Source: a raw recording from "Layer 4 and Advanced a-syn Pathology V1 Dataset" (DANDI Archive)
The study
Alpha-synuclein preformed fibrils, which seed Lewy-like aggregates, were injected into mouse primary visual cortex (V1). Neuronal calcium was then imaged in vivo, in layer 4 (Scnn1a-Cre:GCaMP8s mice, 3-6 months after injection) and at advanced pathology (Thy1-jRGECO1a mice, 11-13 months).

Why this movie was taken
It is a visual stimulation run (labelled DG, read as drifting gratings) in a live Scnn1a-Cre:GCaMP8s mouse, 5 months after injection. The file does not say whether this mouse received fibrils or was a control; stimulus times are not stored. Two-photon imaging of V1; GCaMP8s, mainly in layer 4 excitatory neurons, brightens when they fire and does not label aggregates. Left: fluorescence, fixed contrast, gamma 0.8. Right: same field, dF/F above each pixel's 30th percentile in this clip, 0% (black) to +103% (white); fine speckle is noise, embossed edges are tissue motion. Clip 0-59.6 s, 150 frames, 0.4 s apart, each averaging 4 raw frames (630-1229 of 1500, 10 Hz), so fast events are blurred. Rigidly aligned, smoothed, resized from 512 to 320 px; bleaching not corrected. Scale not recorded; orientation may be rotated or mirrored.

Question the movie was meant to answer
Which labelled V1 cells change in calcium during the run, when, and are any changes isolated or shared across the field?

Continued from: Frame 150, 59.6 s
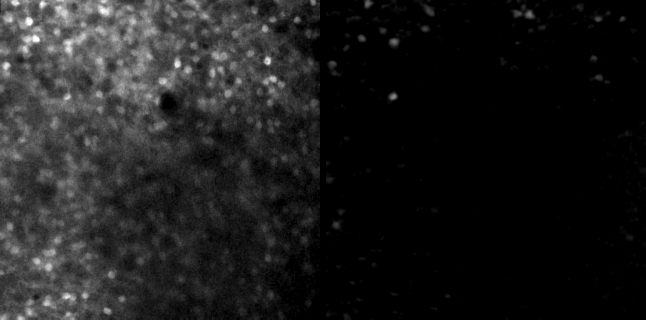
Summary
Layer 4 excitatory neurons relay thalamic input; their spikes admit calcium, which brightens GCaMP8s until it is cleared. Two patterns ran together throughout. Small, changing sets of cells gave transients that often rose within about 0.8 s and faded over roughly 2 s, though some stayed high for 5 s or more, long enough to require continued firing. Neuropil calcium rose and fell across the whole field, the dim sector included, by about 10-35%: near 0.4-2.0, 8.8, 12.0-12.8, 16.4, 19.6-24.0, 28.0, 30.4, 32.8 (the largest), 37.2, 40.4, 44-46, 48.4 and 52.8-53.6 s, with a weak rise at 55.2 s. Each rise recruited only some somata.

These rises tended to recur about every 4 s, and the number of active somata followed the same rhythm. The largest set of cells was active at 32.0-33.2 s, followed by a compact group beside the vessel at 33.6 s. The sparsest long stretch ran from about 49 to 55 s, interrupted by rises at 52.8-53.6 s, and the clip ended with sparse, cell-specific activity.

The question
Largely answered for cells and timing. The changes are both isolated and shared. Isolated events are clearest when neuropil is low or falling: the top cell at 9.6 s, the right-hand cell at 13.6 s, the lower-left cell at 31.2 s, the lower-central cell at 35.6 s and the top-right cell at 46.4 s. Shared changes are clearest at 8.8, 12.0, 32.8, 36.0-37.2 and 39.6-40.4 s, and local sharing at 33.6-34.4 s. Most shared rises came without measurable in-plane tissue shift, and quiet levels did not decline, so lateral motion and bleaching do not explain them; changes in focal depth or overall brightness remain possible. The 4 s rhythm suggests that part of the shared signal is stimulus-driven. Without stimulus times, individual responses cannot be assigned to gratings or called tuned; without the group or a comparison, nothing follows about fibril effects.

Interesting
1. The shared signal has a 4.0 s rhythm that carries roughly a quarter of its variance, more than random drift would give. The same rhythm, with nearly the same timing from the start of the recording, appears in four other grating runs across three mice and not in one spontaneous run. A grating cycle of 4 s is the likeliest cause, and neuropil is known to respond reliably to gratings in layer 2/3 (PMC5519560). I am fairly confident of the rhythm; the stimulus link is an inference. Logged stimulus times, and a blank screen on the same schedule, would settle it.

2. Three or four neighbouring cells beside the vessel brightened within 0.4 s at 33.6 s, joining others already active. They may share thalamic input or excite one another; orientation preference is only weakly clustered in layer 4 of mouse V1 (PMC5078743). I am fairly confident of the co-activation, but not its cause. Correlating distance with activity across repeated, time-stamped gratings, with neuropil subtracted, would test whether such clusters recur.

3. Some cells return. A left-hand cell fires at 0.0, 11-13, 15-21, 52-53 and 56-59.6 s; the top-right cell at 25.6, 38.8 and 46.4 s; the right-hand cell of 13.6 s reappears at 18-20 s and within the 33.6 s cluster. This could reflect a preferred stimulus repeating or high intrinsic excitability. The recurrence is likely real; its meaning is a guess. Aligning traces to stimulus direction and to blank-screen periods would decide.

